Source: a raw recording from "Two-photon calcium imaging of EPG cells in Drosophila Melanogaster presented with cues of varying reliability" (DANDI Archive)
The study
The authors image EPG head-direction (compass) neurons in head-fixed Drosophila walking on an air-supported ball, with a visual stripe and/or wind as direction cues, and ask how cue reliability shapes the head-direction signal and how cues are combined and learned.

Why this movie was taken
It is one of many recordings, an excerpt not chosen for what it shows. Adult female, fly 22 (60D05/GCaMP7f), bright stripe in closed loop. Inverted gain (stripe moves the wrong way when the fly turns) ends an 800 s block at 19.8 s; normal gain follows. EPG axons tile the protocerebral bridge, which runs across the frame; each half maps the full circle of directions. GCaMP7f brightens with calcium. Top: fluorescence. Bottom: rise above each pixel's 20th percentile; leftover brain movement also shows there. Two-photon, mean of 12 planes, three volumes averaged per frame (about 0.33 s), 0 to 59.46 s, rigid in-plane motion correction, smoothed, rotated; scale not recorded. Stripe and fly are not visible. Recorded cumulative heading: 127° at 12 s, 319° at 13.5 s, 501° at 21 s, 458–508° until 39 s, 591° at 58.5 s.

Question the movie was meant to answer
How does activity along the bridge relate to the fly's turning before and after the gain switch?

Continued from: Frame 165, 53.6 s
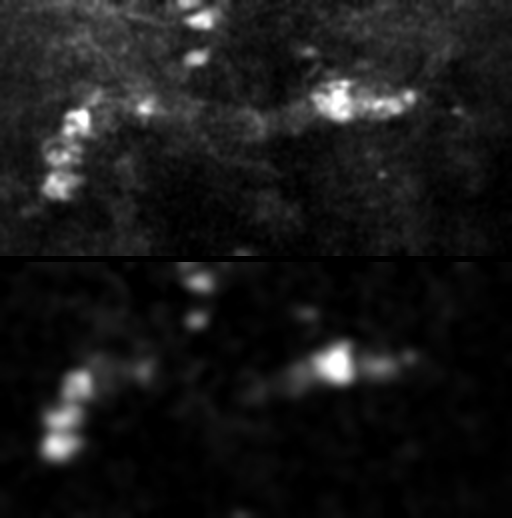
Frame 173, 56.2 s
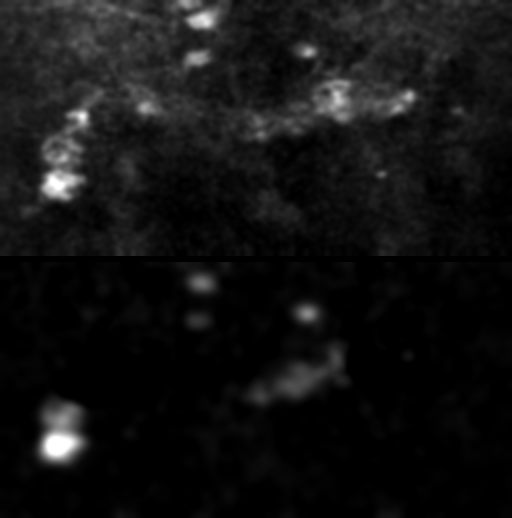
The compass keeps rotating in the sense seen as heading rose, first creeping, then stepping. After a brief hold to 53.9 s, both copies clear their trailing edges by 54.6 s: the bend dims in one half, and the partner's outer glomerulus falls silent. The bump dims slightly, then between 55.2 and 55.9 s the lateral end brightens strongly while the partner leaves its inner glomerulus for two dimmer ones toward the midline. It holds there at 56.2 s, near its 45.1 s position.

The net shift is about one glomerulus, near 50°. Recorded heading rises from 550° at 54 s to 579° at 55.5 s and 590° at 57 s, so a slow forward turn acting through PEN input, with the stripe agreeing, explains it. At 45 s, in nearly the same bump position, heading was 574°. The partner dims as the lateral end peaks, again suggesting uneven signal.

The two spots keep fading while the lateral end is brightest, consistent with tuning to the wrap-around direction. A third spot brightens with the step, as it did with the lateral end at 2.3 s, and may be a cell body tuned to that end.

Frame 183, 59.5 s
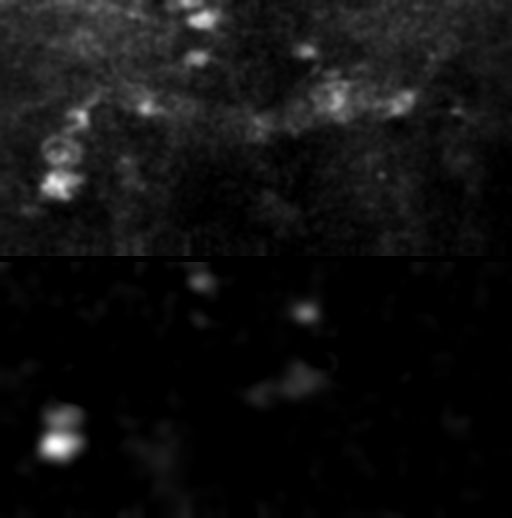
The compass holds its direction to the end of the recording while both copies slowly weaken. The lateral-end glomerulus of one half stays dominant with its dimmer neighbour, and the partner stays in the same two glomeruli near the midline, so the bump moves by less than 10° over 3.3 s as summed activity falls by about 40%. Recorded heading is 590° at 57 s and 591° at 58.5 s, so the fly has stopped turning. Dimming in place resembles the hold at 41.5–43.1 s, also without turning, and probably reflects reduced drive as the fly slows or stands, though its forward walking is not shown.

Since 21 s heading has risen 90°, and the bump has moved about 65–75° in the same sense, from the bend and lateral end to mainly the lateral end. With glomeruli this coarse, that is tracking under normal gain, unlike the half-circle slip before the switch. Heading samples along the way agree, apart from the displacement around 49–51 s. One fly and one switch cannot show that gain caused the difference.

The third spot stays lit while the lateral end holds, supporting a cell body tuned to that direction.

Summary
Each EPG compass neuron sends its axon to one glomerulus of the protocerebral bridge, so one heading appears as a bump of calcium in each half. The two copies moved together throughout. In other work, recurrent excitation and broad inhibition sustain the bump, PEN neurons shift it during turns (PMC5440168), and ring neurons tie it to landmarks (PMC12724720).

Under inverted gain, the compass rotated about 135° (0–1.0 s), held and dimmed, and re-formed elsewhere near 6 s. It swept roughly 240° from 12.1 to 13.7 s, crossing the edge of the map, held near the bend, then dimmed, broadened and fell back at 18.3–18.9 s. It turned forward again around the switch at 19.8 s.

Under normal gain, it rocked by one to two glomeruli until about 40 s, moved outward by 44.4 s, swung back and returned (45.1–46.7 s), straddled the wrap-around from 48.7 to 51.3 s, swept back about 200–230° and returned by 53.6 s. It settled at one lateral end by 55.9 s and faded in place to 59.5 s.

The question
The bump moved in the same sense as the fly's turns both before and after the switch, so turning input, not the inverted stripe, set its direction during clear turns (12–13.5 s: heading +192°, bump about 205°). Under inverted gain, however, bump and heading lost register: near 6 s the bump changed by about 130° while heading moved 25°, and at 18–19.5 s it went back about 95° while heading rose 105°. Under normal gain the offset was far steadier (circular spread about 36° against 72° before). Similar headings recalled similar positions: mid-bridge near 463–468° (39, 52.5 s) and one more lateral position near 550° (42, 54 s). Leaving out 49.5 and 51 s, bump and heading correlate at 0.94, the bump moving about 1.3 times as far.

Three other flies crossed the same switch: in two the offset also steadied, in one it did not. Heading is sampled every 1.5 s, glomeruli are coarse, and the fly turned less after the switch, so steadier tracking is well supported here but its cause is not established.

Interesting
First, both slips under inverted gain happened while the bump was weak: near 6 s and at 18.3–18.9 s, when it also spread over five or six glomeruli. Activity faded at the old site and rose at the new one without the edge glomeruli lighting in passing. A weak bump may be easier for conflicting visual input to move. I am fairly confident of the slips, less so of the mechanism. Test: image faster with ball tracking, and jump the stripe at high and low bump amplitude.

Second, from 48.7 to 51.3 s under normal gain the bump stood about 75° forward of its preceding offset while heading stayed at 532–545°, then swept back far more than the fly turned and regained its offset. Self-motion error or leftover learning from the inverted block could push it off, and the stripe could pull it back. The displacement is clear; the cause is a guess. Test: compare stripe and darkness, and count such events with time since the switch.

Third, both copies dim when the fly stops turning (6–9, 41.5–43.1, 56–59.5 s) and brighten before or as rotation resumes, under both gains. Other work finds larger EPG bumps at higher turning speed (PMC12724720). Forward walking is not shown. Test: relate amplitude to forward and turning speed.

